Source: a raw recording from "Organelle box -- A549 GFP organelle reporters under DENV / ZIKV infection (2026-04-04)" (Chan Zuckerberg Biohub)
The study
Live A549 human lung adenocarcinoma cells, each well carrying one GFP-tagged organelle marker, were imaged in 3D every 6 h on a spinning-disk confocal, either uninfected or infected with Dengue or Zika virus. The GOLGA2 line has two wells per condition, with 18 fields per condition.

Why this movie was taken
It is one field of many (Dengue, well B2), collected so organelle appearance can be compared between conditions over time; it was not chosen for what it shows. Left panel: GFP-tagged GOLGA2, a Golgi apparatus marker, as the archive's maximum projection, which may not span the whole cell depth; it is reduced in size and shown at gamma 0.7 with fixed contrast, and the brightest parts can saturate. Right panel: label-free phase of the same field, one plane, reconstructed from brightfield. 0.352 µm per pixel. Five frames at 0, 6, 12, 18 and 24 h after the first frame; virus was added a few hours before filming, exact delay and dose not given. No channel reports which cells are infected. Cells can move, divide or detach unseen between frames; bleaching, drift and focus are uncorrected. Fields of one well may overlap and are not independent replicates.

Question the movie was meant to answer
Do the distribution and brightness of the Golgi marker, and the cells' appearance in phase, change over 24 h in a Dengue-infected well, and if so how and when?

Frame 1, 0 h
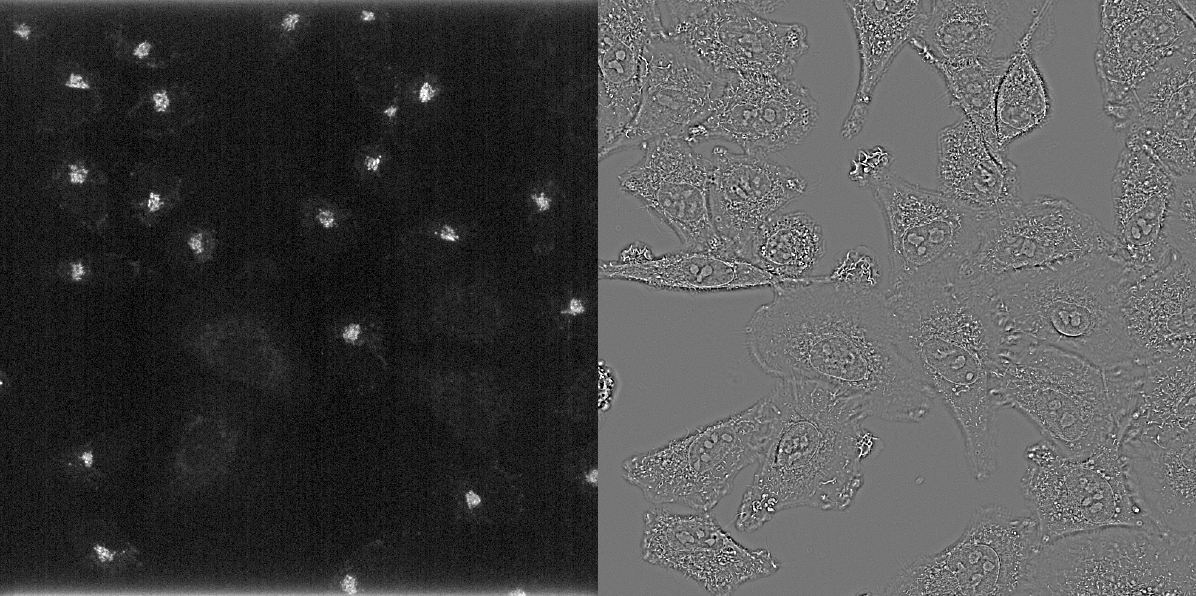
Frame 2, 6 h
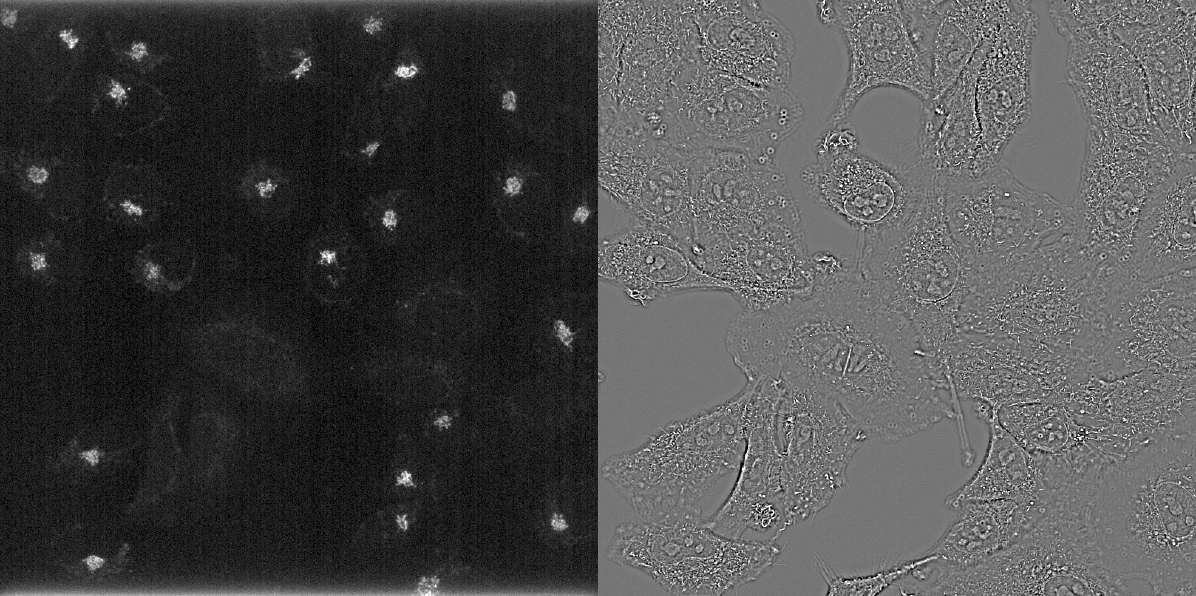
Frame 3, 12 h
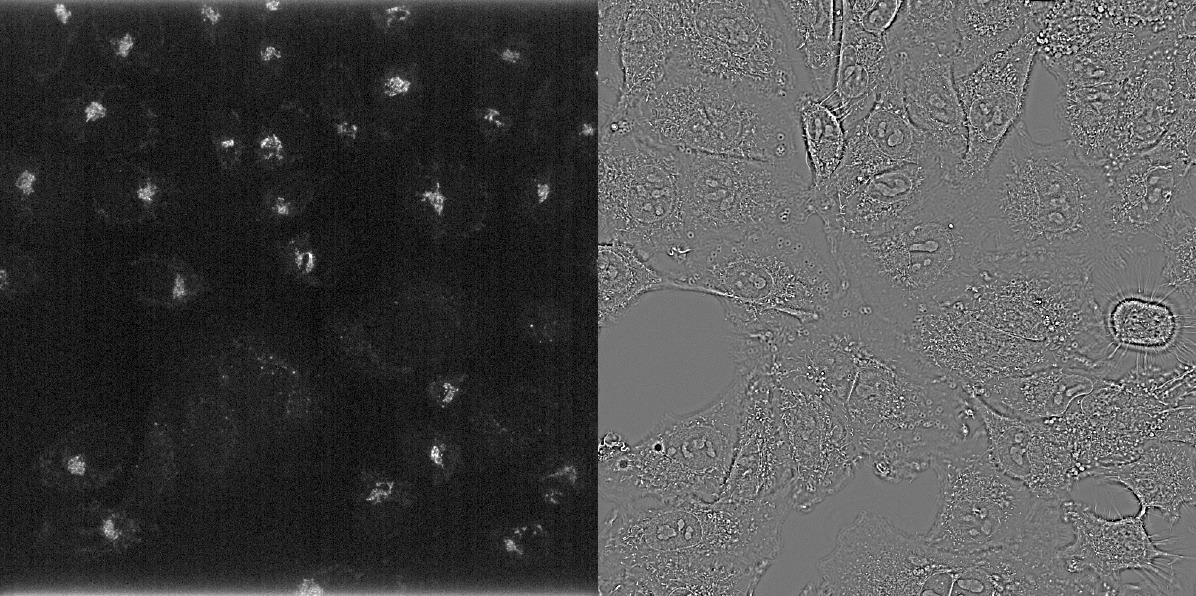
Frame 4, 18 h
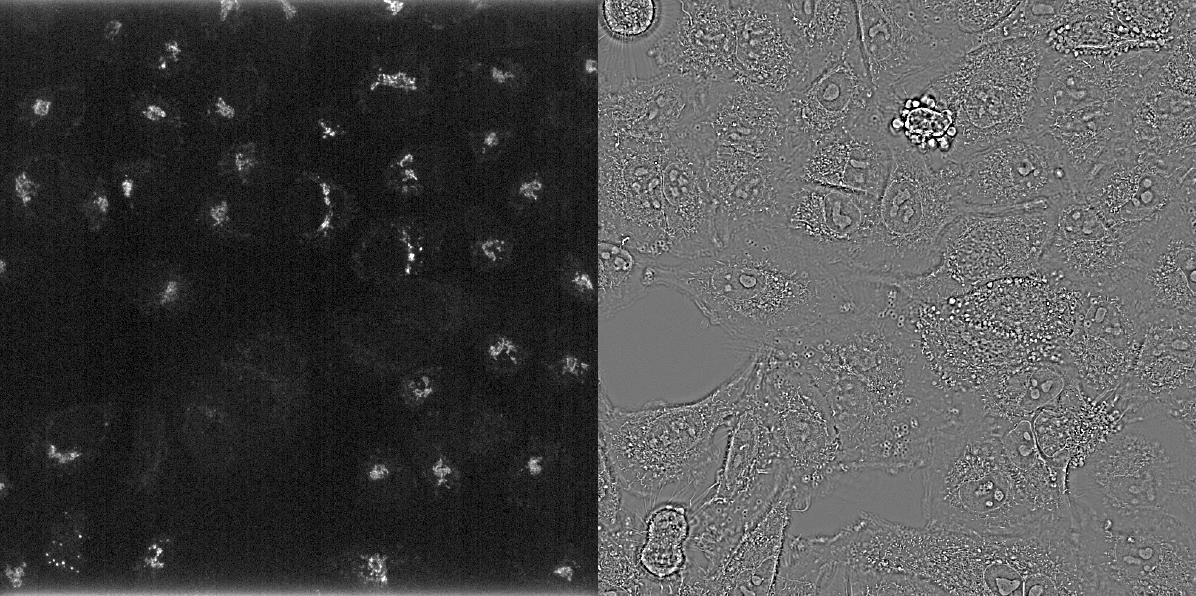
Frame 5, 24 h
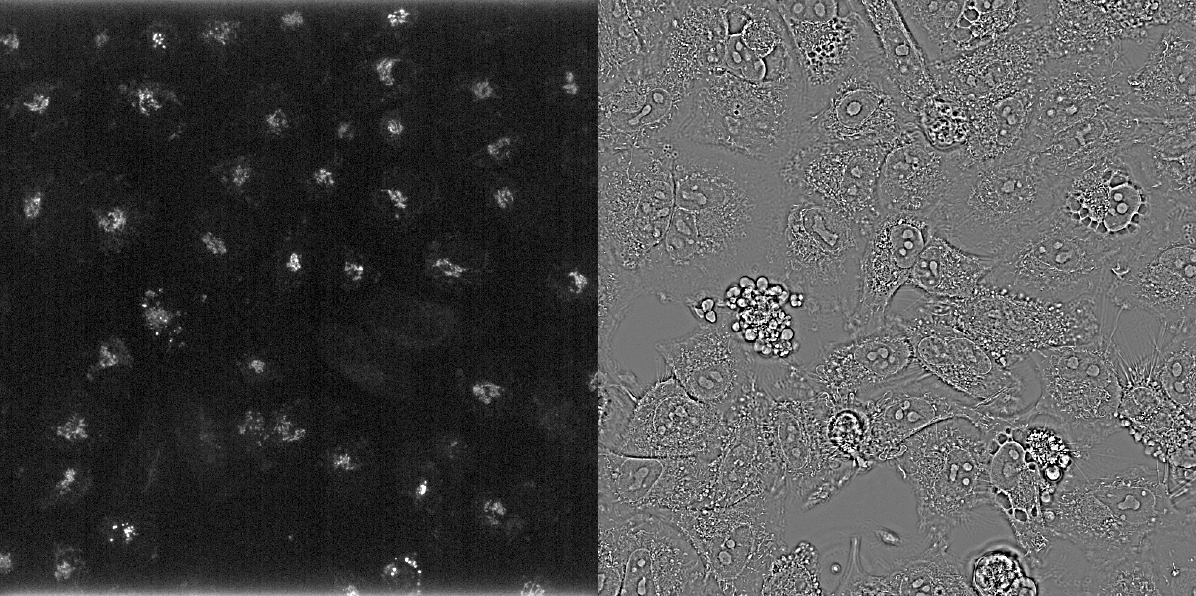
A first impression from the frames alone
Ribbon loosening precedes vacuoles and most death, involves only part of the population, and stays juxtanuclear. Seen: clusters are compact at 0 and 6 h, about a third are ragged at 12 h, and about half at 18 and 24 h, without widespread scattering. Vacuoles and multiple deaths come at 24 h. Notes: uninfected fields stay at about a tenth. Established: Dengue and NS1 expand the GM130 pattern (PMC8648732). Inference: the split population may correspond to infected and uninfected cells, making Golgi openness a possible early live readout. The plateau from 18 to 24 h could reflect saturation, loss of dying cells or dilution by division.

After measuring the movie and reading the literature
Golgi loosens in Dengue wells by 18 hours
In four fields from two cell cultures given Dengue virus, the compact Golgi was ragged in 85 of 149 cell-sized clusters by 18 hours of filming, against 9 of 100 in uninfected fields, but which cells were infected is unknown.

What cannot be tested comes first. No channel marks infected cells and cells were not tracked over 6 h gaps, so neither "open means infected" nor "opens before it dies" is shown for any single cell. The test for two discrete groups came out against them.

What is seen: the Golgi normally sits as a compact ribbon beside the nucleus. In the main Dengue field open clusters go 1/19, 1/22, 11/24, 18/29, 17/34 over 0-24 h. Shuffled scoring by eye agrees: 0/16, 0/16, 7/16, 10/16, 10/16, against 3/80 in uninfected crops. The reader's fractions hold, slightly low for this field.

Across four Dengue fields in two wells, open clusters rise from 13/84 to 85/149 at 18 h and 84/157 at 24 h; three uninfected fields are 8/66, 9/100 and 16/116. Field medians do not overlap at 18 or 24 h. The fields are uneven: B2 field 3 starts at 7/17 and ends at 17/37, B5 field 5 is 8/18 already at 6 h, and B5 field 1 changes in solidity but little in median size.

Could the images have made it? The display is a gamma-adjusted maximum projection that may miss cell depth and can overlay separate planes, and true 3D spread is unknown. Both arms were processed identically. Dimming creates no openness. Blur cuts Dengue open counts to 42/148 at most, while two uninfected fields stay 3/74, and Rg is unaffected. A focus difference could change the fractions, but is unlikely to produce the difference.

Loosening is mostly local: 26/306 clusters exceed 4 µm Rg, with some scattered puncta and long arcs. "Juxtanuclear" is by eye.

Order is a population statement. Opening precedes the main rise in rough phase texture in three of four fields; in B5 field 1 both rise at 18 h. Isolated dying cells are present at 12 h. Openness is as common in cells of ordinary texture (40/75 at 18 h), so it is not only a dying-cell feature.

Dengue is the best cause, direct or through bystander effects; mechanism and plateau are open. Golgi expansion is known in fixed Dengue- and Zika-infected cells at 48 h (PMC8648732, opened), and in Zika-infected glioma cells the Golgi becomes more dispersed around the viroplasm at 24 h (PMC8699624, opened). Left as new: live timing and fraction in A549. Decisive test: viral antigen staining in the same cells at 12-18 h.

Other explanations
1. Indirect effect on bystanders (interferon, secreted NS1, stress): about 15% as the main cause; not testable here.
2. Pre-death fragmentation only: about 7%. Against: openness is as common at ordinary as at rough phase texture (38/65 and 33/69 at 24 h). For: texture is crude, and cells about to die cannot be recognised; in B5 field 1 opening and rough texture rise together.
3. Crowding or division: under 5%. Solidity is unrelated to neighbour count, and dense uninfected fields stay compact. Time since division was not measured.
4. Bleaching, dimming, focus, projection, thresholds: about 3%. Clusters in the opened uninfected fields dim too but shrink; synthetic dimming and blur do not reproduce the difference.
5. Well or plate position: about 5%; two wells per arm agree, but that is few.
The 18-24 h plateau: loss of dying cells, saturation and dilution by division cannot be separated.

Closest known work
Nearest: PMC8648732 (opened). Dengue and Zika expand GM130 staining in BHK-21, Vero E6 and mosquito cells fixed at 48 h after infection (MOI 3); NS1 expression also tested. Same: same protein and virus, expansion against compact controls. Differs: fixed, one late time, other cells. Left as new: live A549 time course, onset, share of clusters open over time.
PMC8699624 (opened): in Zika-infected SNB19 cells at 24 h, Golgi goes from a single unit to a more dispersed structure on or at the core of the viroplasm. Same: partial dispersal around a compact viral compartment. Differs: Zika, glioma cells, fixed staining.
PMC9640912 (opened): live ER reporter for Dengue; the Golgi appears only as a future extension.
PMC7925091 (abstract only): hepatitis C virus triggers Golgi fragmentation.
PMC10754076 (abstract only): live imaging of flavivirus ER compartments converging near the nucleus.

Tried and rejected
Two populations: two-Gaussian fits to solidity beat one in uninfected cells too (skewed bounded measure); for log Rg in Dengue at 18 h one component is preferred (BIC 134 against 140), though two are preferred at 24 h (169 against 159) as overlapping components with Ashman D 0.2, not separate groups. Not supported.
First smooth/rough phase split was too permissive (139/149 rough at 18 h) and was replaced by a check.
First dimming run returned nothing and was redone.
Within-cell correlation of solidity with texture: none (Spearman -0.12 at 18 h, -0.06 at 24 h), so openness does not predict local phase change at the same time.
Per-cell tracking was not attempted: 6 h gaps with movement and division. Dying and vacuolated cells were not counted cell by cell.

